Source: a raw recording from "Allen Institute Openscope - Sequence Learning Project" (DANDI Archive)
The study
Head-fixed mice on a wheel passively watch three 2 s greyscale natural movie clips (A, B, C) while a multi-plane two-photon microscope images four visual cortical areas at two depths each. Random-order sessions come before and after training sessions with the fixed order A-B-C. The study asks whether cortical neurons come to predict a learned sequence, and whether this is common to several areas.

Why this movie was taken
It is one of many routine recordings, not chosen for its content. Training session, repeats 282-292 of 500, 28 min in, no earlier training on record. Awake male mouse 683238, 100 days old, Cux2-CreERT2;Camk2a-tTA;Ai93(TITL-GCaMP6f); anteromedial visual cortex (AM), 165 µm deep. GCaMP6f in upper-layer excitatory neurons brightens when a cell fires. Left: fluorescence. Right: same field as dF/F against each pixel's median in this clip, 0% black to +49% white. Flickering speckle is noise. The 142 frames span 59.32 s, about 0.42 s apart, each averaging 4 raw frames, so fast events are blurred; also motion-corrected, cropped, shrunk and smoothed. Pixels 1.2 µm. B is on at 0 s; C starts at 0.8 s, A at 2.8, B at 4.8, then onward every 2 s without gaps, to B at 58.9. Recorded running speed is 0 throughout.

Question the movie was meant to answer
Which cells, if any, change in brightness, when, and does this relate to the clips?

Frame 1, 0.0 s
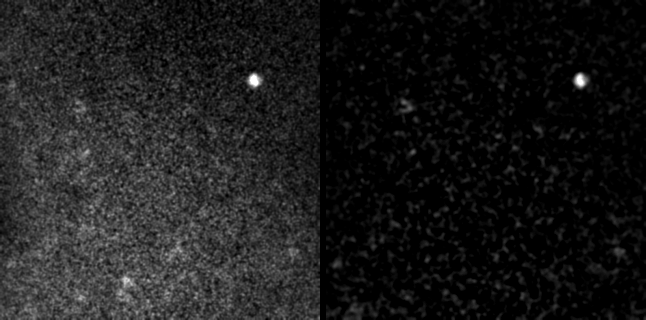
This is a sheet of upper-layer (layer 2/3) excitatory neurons in AM, a higher visual area that receives input from primary visual cortex and other cortical and thalamic sources. These pyramidal cells excite one another and are held in check by local interneurons, which carry no GCaMP here, so in other work only a few of them fire strongly at a time. When a cell spikes, calcium enters through voltage-gated channels and binds GCaMP6f. The signal then outlasts the spikes by several hundred milliseconds, so brightness reports recent firing. The repeating A-B-C clips test whether cells respond to particular images or come to anticipate the next one. With no running recorded, locomotion should contribute little.

At this moment, 1.2 s into clip B, the population is mostly quiet. One soma-sized cell shines far above its own median in dF/F, so it has probably just fired a burst, though whether the burst is rising or decaying cannot be told from one frame. A second cell is weakly elevated as a broken ring, as expected when GCaMP fills cytoplasm around a dark nucleus. Another cell is bright in raw fluorescence but barely stands out in dF/F, so it is near its usual level. One frame cannot link any of this to clip B; recurrence across repeats would be needed.

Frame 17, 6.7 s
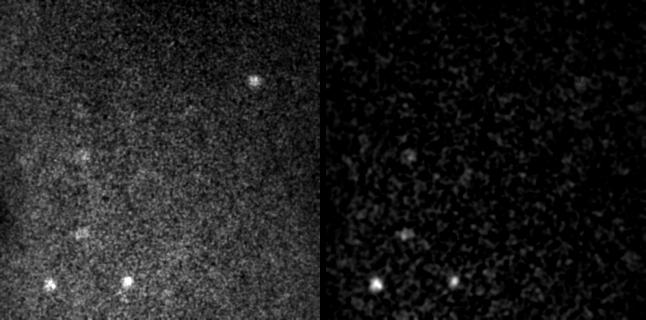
Firing passes from one strongly active neuron to a few others, while most of the sheet stays quiet. The dominant upper-right cell was already fading at the first frame: its GCaMP6f signal falls through the rest of B to about a third by the switch to C, then leaps to the top of the dF/F scale 0.5 s into C. So one burst ended in B and a stronger one began in C. The second stays high through C, sinks through A and nears its median by the end of this B. That decline over several seconds outlasts GCaMP6f's usual decay after a brief burst, so the cell probably kept spiking at a falling rate, although slow clearance of a large calcium load could contribute.

Left-centre cells are active 1.0 s into A. At 1.4 s into A, a central neuron jumps from background to near the top of the scale, with a weaker upper cell beside it in time; the central one has largely faded about a second later, suggesting a short burst. Now, at the end of B, two other cells are active; one is the cell near its usual level earlier.

The dominant cell shows no comparable response in this B and burst in C, which weakens a reliable link to B. Spontaneous activity or changing arousal remains possible.

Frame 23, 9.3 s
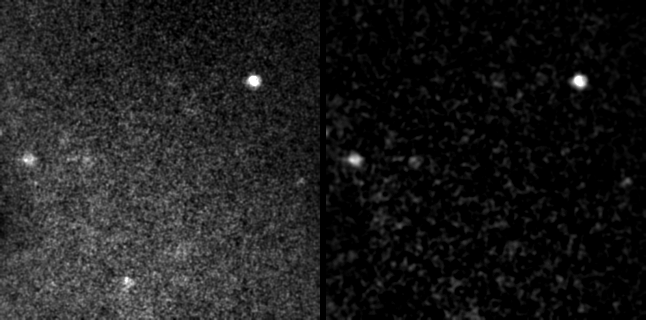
Activity turns over again as C plays and gives way to A, with separate neurons firing at different times over only a slight, brief rise of the diffuse background early in C. The lower-left neuron stays bright into early C, then loses most of its GCaMP6f signal within about half a second, consistent with spiking having stopped and calcium being cleared. Its active neighbour fades too, but fires again about 1.2 s into C and decays over the next second, so its activity comes as repeated short bursts.

Around the C-to-A switch, the upper-right neuron that was dominant at the start, back at its median late in C, jumps in dF/F and is still climbing. A cell at the opposite edge joins it half a second into A, when a left-centre cell also begins to show. The upper-right rise could reflect the onset of A, anticipation or spontaneous firing, but its earlier burst began half a second into C, so one fixed clip trigger already looks unlikely. The opposite-edge response could follow A, but needs to recur.

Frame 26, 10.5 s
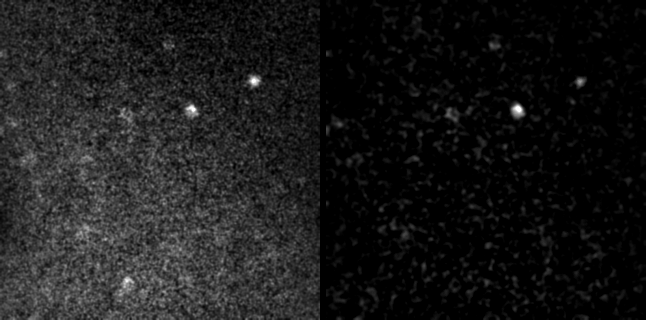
Activity passes to the central neuron during A, about 1.3 s after the clip begins. It is at background at 0.9 s into A, strongly bright by the next sample and still bright late in A, as expected if it began with a burst and kept firing or retained calcium. This is the same neuron that burst in the previous A, at almost the same phase, and it stayed silent through the B and C between. Two matching events are few, but images in the second half of A become a real candidate for its drive.

The upper-right neuron that rose around the C-to-A switch peaks early in A, then loses most of its dF/F within about a second. This is much faster than its previous multi-second decline, supporting continued spiking then, although a smaller calcium load now could also contribute. The cell at the opposite edge fades as well. A left-centre cell is active from half a second into A, peaks as the central neuron starts and then fades; its site also glowed in the previous A. Two faint ring-shaped cells now barely exceed the noise; the upper one also showed late in the previous A.

The staggered timing argues against a shared arousal surge or one common A-onset response, and fits cells driven by different moments of the clip.

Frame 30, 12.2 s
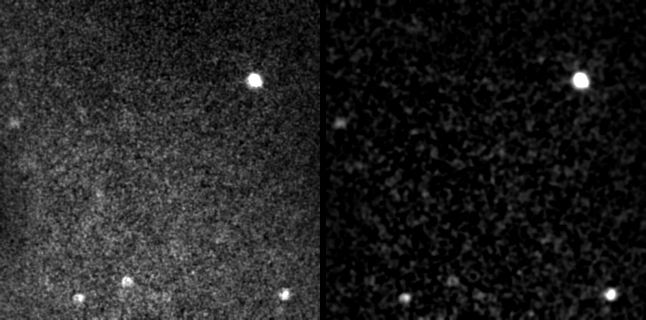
Firing moves to the field's edges as A gives way to B. The central neuron loses most of its GCaMP6f signal across the switch and is near background 0.6 s into B, as expected after a short burst whose calcium is being cleared. A lower-left neuron, different from the one active at the end of the last B, is faint at that point, peaks about 1.0 s into B and is already declining. A lower-right neuron follows one sample later and is now bright.

The upper-right neuron, only weakly above its median since its last bout, then jumps to the top of the dF/F scale within one 0.42 s sample, implying a strong new burst. A weak cell also appears at the left edge, and the diffuse background rises slightly at the same time, so a broader input may accompany these cells; a small change of focus would look similar.

The upper-right neuron's bursts have now begun at three different phases, half a second into C, at the C-to-A switch and 1.4 s into B. It was also bright in the first B, but fading, and it gave no burst in the second. Irregular, spontaneous bursting therefore fits better than drive by clip B.

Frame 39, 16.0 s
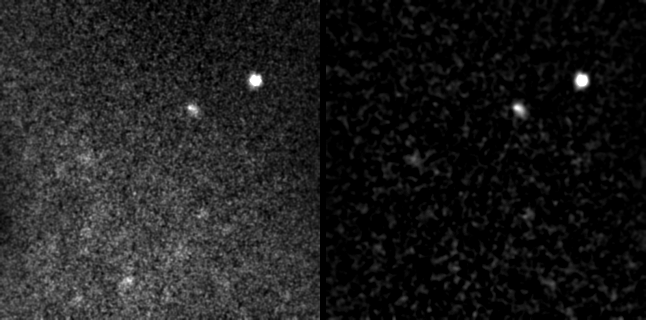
The upper-right neuron keeps firing while, during A, the central neuron bursts for the third time at the same point of the clip. The upper-right cell has held GCaMP6f at the top of the dF/F scale from late B through all of C, and its saturated area shrinks only now, 1.2 s into A. A plateau of over 3 s far outlasts decay from one burst, so spiking probably continued, although saturation hides changes in rate. Its first long bout was also high through C and waned in A, but began in C rather than B, so the two share a course more than a trigger.

Other cells show smaller events. The left-edge cell strengthens at the end of B and fades by 0.7 s into C. The lower-left cell holds a moderate signal until then and drops soon after, while the lower-right cell declines slowly and fades in A. The raised background lasts into early C and then subsides. A cell below centre rises late in C, peaks just before A and fades.

The central neuron is near background 0.8 s into A and bright at 1.2 s, as at 1.3-1.4 s into the two previous As, with no burst in any B or C so far. Three in three strongly favours drive by A's images over chance; with a fixed order, anticipation of B is not excluded.

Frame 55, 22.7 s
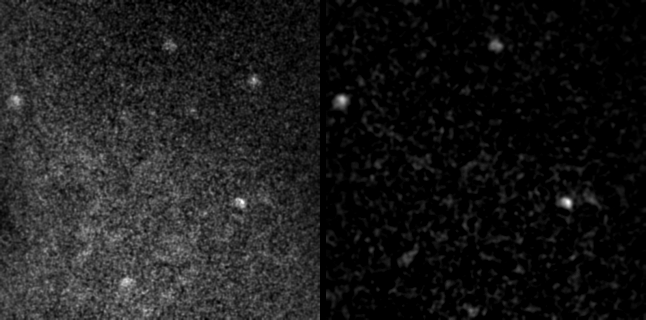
The sheet falls nearly silent, then several separate neurons fire again in A. The upper-right neuron leaves saturation by 0.4 s into B, dims gradually through B and early C, and reaches its median late in C with no new burst visible. This slow fade suggests tapering spiking plus clearance of a large calcium load. Having gone a B without re-firing, it fits intermittent bouts better than a reliable B response, although adaptation after its long bout could also suppress it.

The central neuron, whose burst carried on late into the last A, is nearly gone by early B. In the present A it brightens again at 1.5 s, at less than half its earlier amplitude, so its timing to A holds for a fourth time while its gain drops. The left-centre cell that was active in the two previous As brightens again from 0.7 s, peaks near 1.1 s and fades, which strengthens a second A-related response, slightly earlier in the clip. Smaller events come and go elsewhere: a lower-left cell early in B, and a ring-shaped neighbour at left-centre late in B.

Now, just before B, left-edge, top and right-hand cells are active together; the top cell also showed late in two earlier As. Late-A images, anticipation of B or spontaneous co-firing could each explain this.

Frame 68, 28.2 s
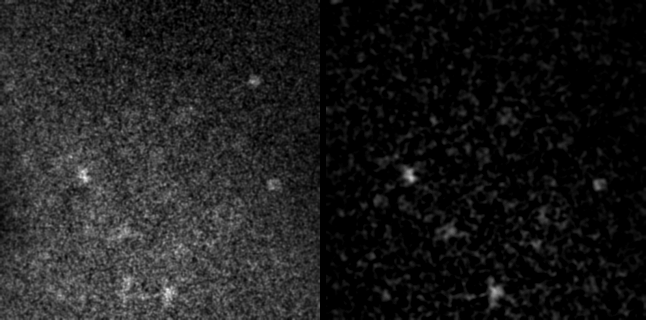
The late-A group goes quiet as B plays, and different neurons become active around the next C-to-A switch. By 0.8 s into B, the left-edge cell is at background and its two partners are nearly so, suggesting brief bursts followed by calcium clearance. A bottom-edge cell peaks late in B and fades in C. The upper-right neuron stays near its median through a second B, further weakening a reliable B response.

A right-hand neuron, distinct from the late-A one, is faintly active in C, bright 0.5 s into A and now dimming. Its firing began before A, through C drive, anticipation or spontaneous activity.

A left-centre cell is bright early in A and again now, but it lies about 20 µm from the one that fired in earlier As, and that cell stays silent. The central neuron, which burst in four As in a row, is also at background 1.4 s into this one. Both A-related cells therefore skip together, so their drive by A is not obligatory; falling gain, adaptation to the repeated clip or a change of state could each silence them.

A lower cell also brightens diffusely.

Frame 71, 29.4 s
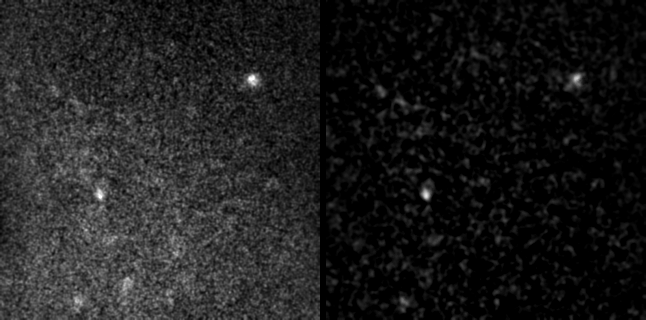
Firing passes between two neighbouring neurons as A gives way to B. The left-centre cell is brightest 1.8 s into A, then drops sharply by 0.2 s into B and is soon at background, consistent with clearance after firing stops. A second soma, roughly 30 µm away, shows a faint hint late in A, brightens by 0.2 s into B and strengthens further. Neither is the left-centre cell that fired in earlier As, and that cell and the central neuron stay silent to the end of this A. So the two A-related neurons skip a whole presentation while neighbours fire.

The right-hand neuron is gone too, and the diffuse lower cell fades. An upper-left cell rises briefly, then weakens.

The upper-right neuron stays near median until 0.2 s into B, then brightens by 0.6 s, probably starting a new burst. It skipped two Bs, its last B onset was later, at 1.0-1.4 s, and other bursts began in C and at a C-to-A switch, so chance overlap of spontaneous bursts with B is a likely explanation.

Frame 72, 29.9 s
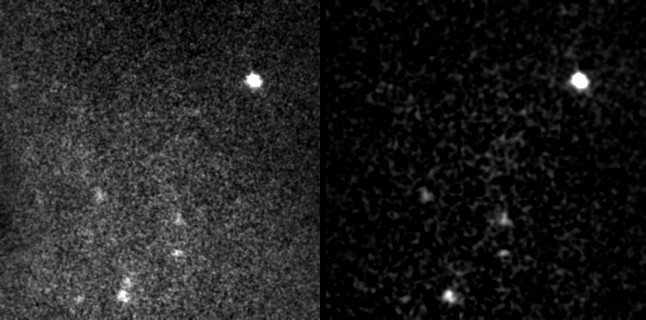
The upper-right neuron turns its weak early signal into a strong burst, while firing elsewhere in the sheet changes hands. Its GCaMP6f signal climbs from moderate to the top of the dF/F scale in one 0.42 s sample, implying that spiking sharply accelerated as B approached its midpoint. It is now about 1.1 s into B, a little before the phase at which it jumped in the third B. Two B onsets are roughly aligned, but the burst early in C, the one at a C-to-A switch and the skipped Bs leave irregular bursting as the simpler reading.

The second left-centre cell loses about half of its signal in the same sample, suggesting that its burst is ending and its calcium is being cleared. A bottom neuron brightens strongly, and two cells below centre rise weakly. Lower-left cells also fired in two earlier Bs, but those were different neurons, so this is not a recurrence.

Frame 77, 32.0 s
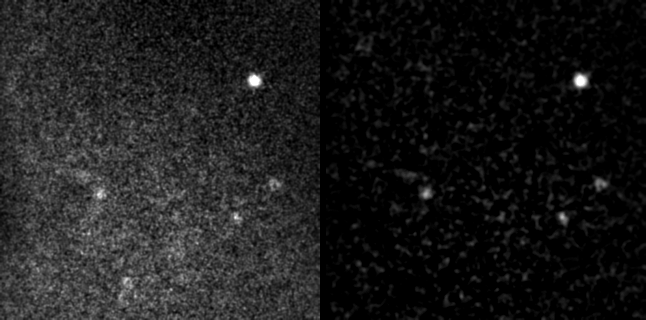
The upper-right neuron's burst peaks and begins to wane, while smaller bursts end around it and others begin. Its saturated core is largest about 1.5 s into B, then shrinks gradually through the switch to C, though its centre is still saturated 1.2 s into C. In the third B's bout the shrinkage came only in A, so spiking probably tapers sooner this time, or less calcium accumulated. Bouts from this cell thus differ in length as well as in when they start.

The bottom neuron fades within about 0.8 s, consistent with a brief burst. One of the cells below centre strengthens late in B, peaks just before C, and is nearly gone by 1.2 s into C, as expected from a short burst followed by clearance.

The second left-centre neuron, silent since late B, now fires again alongside two right-hand cells, one of which was active around the last C-to-A switch. All three appear within one sample, so mid-C images could drive them together, but chance co-firing is possible. The left-centre neuron's activity in both B and C argues against strict selectivity for one clip.

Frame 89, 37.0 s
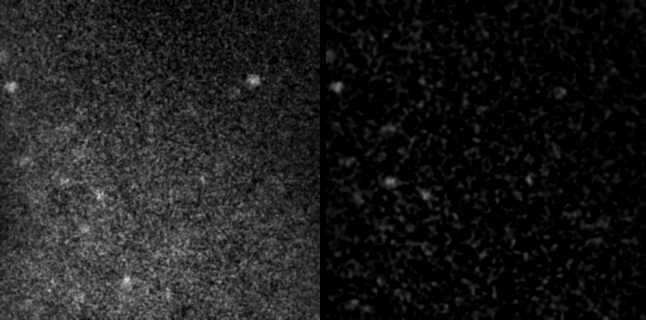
Firing shifts from the upper-right neuron to left-sided cells, and then the sheet falls nearly quiet. The upper-right neuron leaves saturation around the C-to-A switch, fades through A and is near its median by 0.5 s into B. It does not re-fire by 1.4 s into B, the latest phase of its B onsets. Each long bout has now been followed by a silent B, as expected if the cell adapts after long firing, though irregular spontaneous bouts would look similar.

The second left-centre neuron peaks near the switch, stays active through late A and is back near background by 0.5 s into B. Its sustained signal suggests repeated spiking, while its neighbour stays weak. The central neuron and the left-centre cell that responded in earlier As are silent in A for the second time running, so their earlier responsiveness has not returned.

A left-edge neuron, silent 1.2 s into A, is very bright one sample later, remains so early in B, then decays. It lies about 17 µm from the left-edge cell that fired late in A two cycles ago, so this is a new neuron's first burst rather than a recurrence; late-A drive or B anticipation would need repeats. Early in C, left-centre sites glow faintly again.

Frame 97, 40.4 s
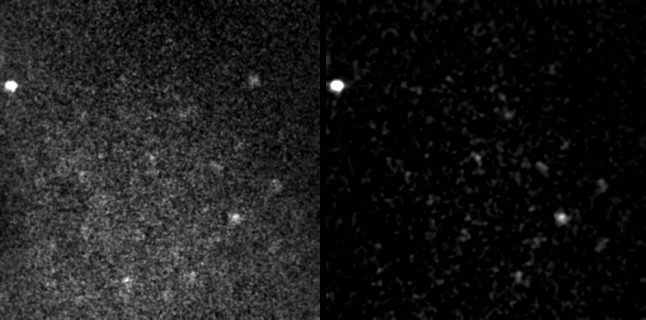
The left-edge neuron fires strongly again in the second half of A, repeating its last-cycle burst. Its GCaMP6f signal decays through C, is at background until 0.6 s into A, saturates by about 1.1 s and is still saturated now. The previous rise fell between 1.2 and 1.6 s into A, so the two match to within about half a second. Images in the second half of A or anticipation of B could drive it, but it was silent in the five As before these two, and chance remains possible.

The central neuron does not fire by 1.5 s into A, its third miss in a row, so the two second-half-of-A cells are active in different stretches of the recording.

Before this, a lower-left neuron flashes 0.6 s into C and is almost gone 0.9 s later, as expected from a brief burst, while the left-centre cells fade. A right-hand neuron, one of the two that lit up in mid-C last cycle, is silent at 0.6 s into C, saturates by 1.5 s, stays bright across the switch and fades only now. Its repeated start in C argues against A onset as its trigger, and its plateau suggests sustained spiking. The upper-right neuron stays near its median.

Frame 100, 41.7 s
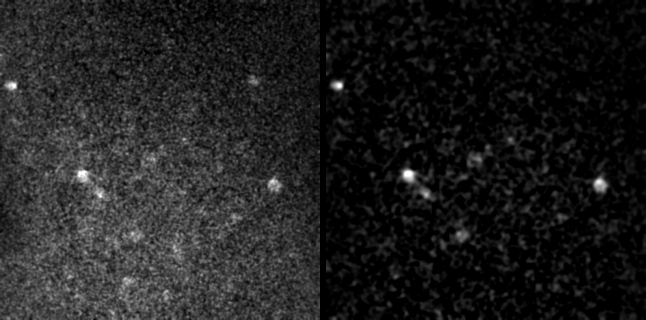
Firing passes from the left-edge and lower-right neurons to a scattered group of cells as A gives way to B. The left-edge neuron stays bright at the switch, then dims steadily through 0.8 s into B, as it did last cycle. This suggests that its spiking tapers and calcium is being cleared, so the late-A bout repeats in its decline as well as its rise. The lower-right neuron fades to near background over the same period.

One of the left-centre pair, weak from the switch to 0.4 s into B, brightens sharply by 0.8 s, when its neighbour joins it. A right-hand neuron rises strongly in the same sample, and two ring-shaped cells near the centre appear faintly. Shared drive from early-B images could recruit them together. The background also looks slightly raised, so a broader input or arousal change is possible, as is chance.

The upper-right neuron remains near its median, but its usual mid-B phase is only just approaching.

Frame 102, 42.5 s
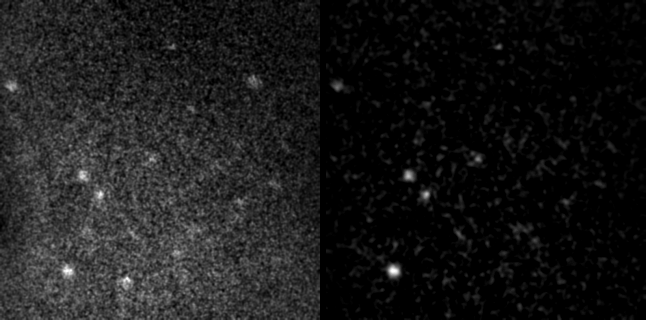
The early-B group breaks up rather than growing into a population-wide response, and a lower-left neuron bursts as B nears its end. That neuron is at background 1.3 s into B but bright one sample later, so its spiking must have begun abruptly. Lower-left cells also fired in earlier Bs and once in C, but they lie 25 µm or more away, so this is another neuron's first clear burst and says nothing yet about timing to B.

The left-centre pair fires in a staggered way: the first cell is already dimming as its neighbour peaks at 1.3 s, and then both decline. The right-hand neuron loses nearly all its signal within 0.8 s, consistent with a short burst and clearance. The raised background has also subsided, so any broader input or arousal change was brief.

The upper-right neuron passes mid-B without re-firing. Its previous long bout was likewise followed by two silent Bs before it burst again, so long pauses are usual for this cell and say little about clip B.

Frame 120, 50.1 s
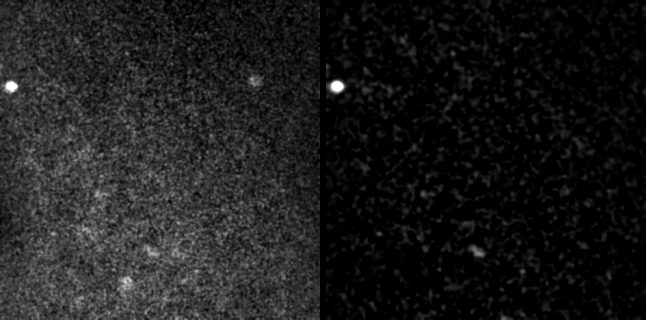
The left-edge neuron bursts strongly in C, outside the late-A phase of its last two bursts. It is near its median 1.5 s into A, rises modestly around the A-to-B switch, is almost quiet at the B-to-C switch, and saturated by 1.3 s into C. The smaller rise keeps a weak trace of the late-A pattern, but the strongest firing is not tied to A, so irregular bursting gains weight.

Before this, the lower-left neuron dims at the end of B, brightens again early in C and then fades slowly into A, so it spiked in at least two bouts. In A, firing is more widespread, including two right-hand neurons, both of which had also fired in C, so they are not selective for A. A faint cell near the centre is not the central neuron of the early As, which misses A a fourth time in a row. The left-centre pair alternates in strength through C, A and B, again arguing against clip selectivity.

The sheet is then nearly silent around the C switch. A cell below centre now rises weakly; it is not the one that fired in an earlier late C. The upper-right neuron shows no long bout for a third B.

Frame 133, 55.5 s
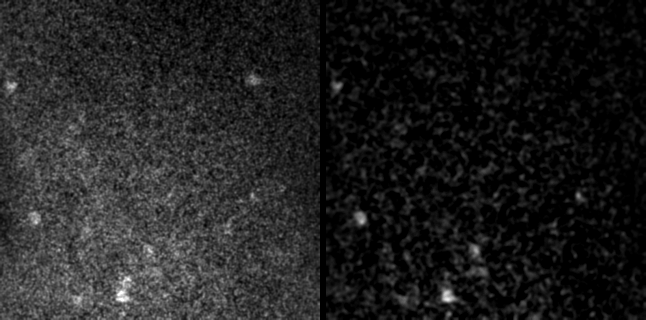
The central neuron that burst in the early As fires strongly again, 1.3 s into A, after four As of silence. Its GCaMP6f signal goes from weak to near the top of the dF/F scale in one sample, is lower at 1.7 s and nearly gone early in B. Returning at its old phase, and at no other phase in between, makes A-related drive with changing gain much likelier than chance.

The left-edge neuron fires a second strong burst at the end of the same A. Its signal falls after the C burst until 1.3 s into A, rises again by 1.7 s, is saturated 0.2 s into B, then fades through late B to a faint trace in C. Renewed brightening requires new spiking, not slow clearance. Late-A images or anticipation of B could bias this cell, although its C burst shows that it also fires elsewhere.

A lower-left neuron flares early in A and is near background by 0.2 s into B; it fired in B and in C before, so it has no fixed clip. The upper-right neuron skips a fourth B in a row, favouring irregular bouts.

Now, 0.7 s into C, left, bottom and below-centre neurons brighten together from near background. Early-C drive could recruit them, but the background is also raised, so a brief broader input remains possible.

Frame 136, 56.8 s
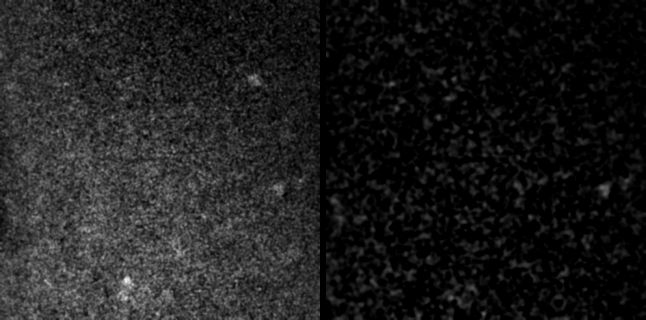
The group that brightened together in early C breaks up within half a second to a second, and only the bottom neuron goes on to a strong burst. Its GCaMP6f signal rises to saturation 1.2 s into C while the left and below-centre neurons drop to about half and then to faint traces, so it kept spiking as they stopped. A common early-C input could still have started all three, with only this cell sustaining its response, but one joint rise cannot exclude chance. The same bottom neuron burst in mid-B half a minute earlier, so it is not selective for C. The raised background has also subsided, so any broader input was brief.

The bottom neuron remains bright at 1.6 s, then falls nearly to background by the switch to A, as expected when firing stops and calcium is cleared. The left-edge trace fades too.

A right-hand neuron appears 1.6 s into C and strengthens modestly by the switch. Its firing therefore began before A, as in an earlier right-hand event, but that neuron is a close neighbour, about 10 µm away, rather than clearly the same cell.

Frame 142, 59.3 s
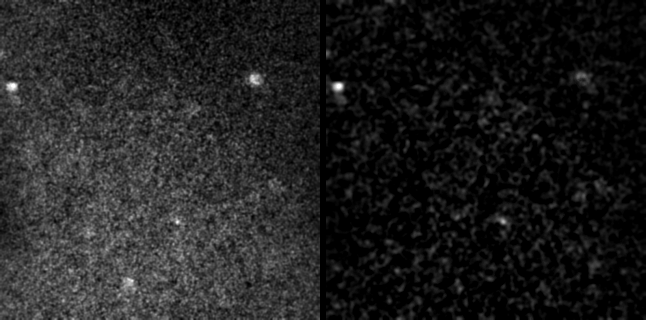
Clip A recruits several separate neurons in turn, including both cells that fired in the early As, and the left-edge neuron again bursts last. The left-centre cell of those As, not one of the later pair, brightens 0.3 s into A and peaks about 1.2 s with the central neuron and a right-hand neuron. All three then fade to near background by the switch to B, consistent with short bursts and calcium clearance. The right-hand neuron was already faintly active in late C, so A onset cannot be its only trigger.

The central neuron has now fired 1.2-1.5 s into A in six of ten As, with no burst at any other phase, which makes it the best candidate for drive by A's images. Its misses came as one run of four, so its gain, not its timing, changed.

The left-edge neuron rises from 1.2 s, saturates at the switch and begins to dim 0.4 s into B. Its late-A firing recurs in four cycles, but its C burst argues against strict selectivity.

The upper-right neuron glows weakly early in B, as before one earlier burst, but the recording ends there. Overall, firing stays sparse and variable, and ten fixed-order repeats cannot by themselves separate image drive from prediction.

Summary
Layer 2/3 excitatory neurons in AM combine visual and cortical input, and inhibition usually keeps their firing sparse. Their spikes admit calcium, which GCaMP6f reports with a delay. Here, most of the sheet stayed quiet while single neurons fired in turn.

The central neuron gave short bursts at one point of the sequence, 1.2-1.5 s into A, at 4.2, 10.1, 16.0, 22.3 (weaker), 52.2 and 58.1 s, and was silent in the four As between. A left-centre cell fired slightly earlier in some of the same As, most clearly at 9.3-10.1, 21.5-22.3 and 57.2-58.1 s.

The upper-right neuron was fading from a burst at 0 s, then had three long bouts, from 1.3 s (early C), 12.2 s (late B) and 29.4 s (B), and a shorter one from 8.8 s (C-to-A switch); none followed after about 36 s. The left-edge neuron burst late in A near 34.5, 40.4, 53 and 59 s, and in C at 50.1 s. Other cells mostly fired for about a second. Slight background rises, at 7.2-7.6, 12.2-13.5, 41.7 and 55.5 s, were brief; no sheet-wide burst was seen.

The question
Yes for a few cells. The central neuron fired in the same half-second of A in six of ten As and at no other phase. When cycles are shifted at random this match is very rare (p<0.001), and it survives correction for the roughly 80 sites tested; the left-centre cell also passes, with a weak cell or two. In other work, V1 neurons answer natural movies in short, well-timed episodes whose strength varies between trials [PMC8397750].

Two other recordings of this mouse show the same field, and the same central soma by position. One day later it fired at this phase in nine of ten As. In a random-order session three days later it fired in all seven complete As, whichever clip followed, and stayed near baseline at this phase of B, C and grey. Clip A is therefore sufficient. B need not follow, although a learned prediction cued by A could look the same.

The upper-right neuron is not clip-locked (p about 0.9): its bursts began in early C, at the C-to-A switch and in B, and in the random session it also burst on grey. The left-edge neuron burst late in four of ten As but also in C; its match does not survive correction. The left-centre pair fired in all three clips.

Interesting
1. The central neuron kept its timing but lost its response between about 23 and 51 s, while left-edge bursts began near 34.5 s. Gain may drift with arousal, adaptation or competing input. The run of misses is clear, its cause unknown. Following both cells over all 500 repeats with pupil size would test it.

2. The upper-right neuron stayed saturated for over 3 s from 12.2 s, while many cells faded within a second. Its soma shows no dark nucleus, unlike the ring-shaped cells, so a heavy indicator load could slow its decay; persistent input or intrinsic excitability are alternatives. I am confident of the difference, not the mechanism. Unsaturated full-rate traces, then targeted electrical recording during imaging, would separate spiking from slow clearance.

3. The left-centre pair, roughly 30 µm apart, sometimes brightened together but peaked in turn (41.7-42.5 s) and later alternated in strength. Firing one layer 2/3 cell in V1 reliably recruits under 1% of neighbours [PMC5911487], so shared input is likelier than a direct link, perhaps with local inhibition staggering the peaks. This is a weak guess. Cross-correlation over the session, then photostimulating one cell while imaging the other, could test it.

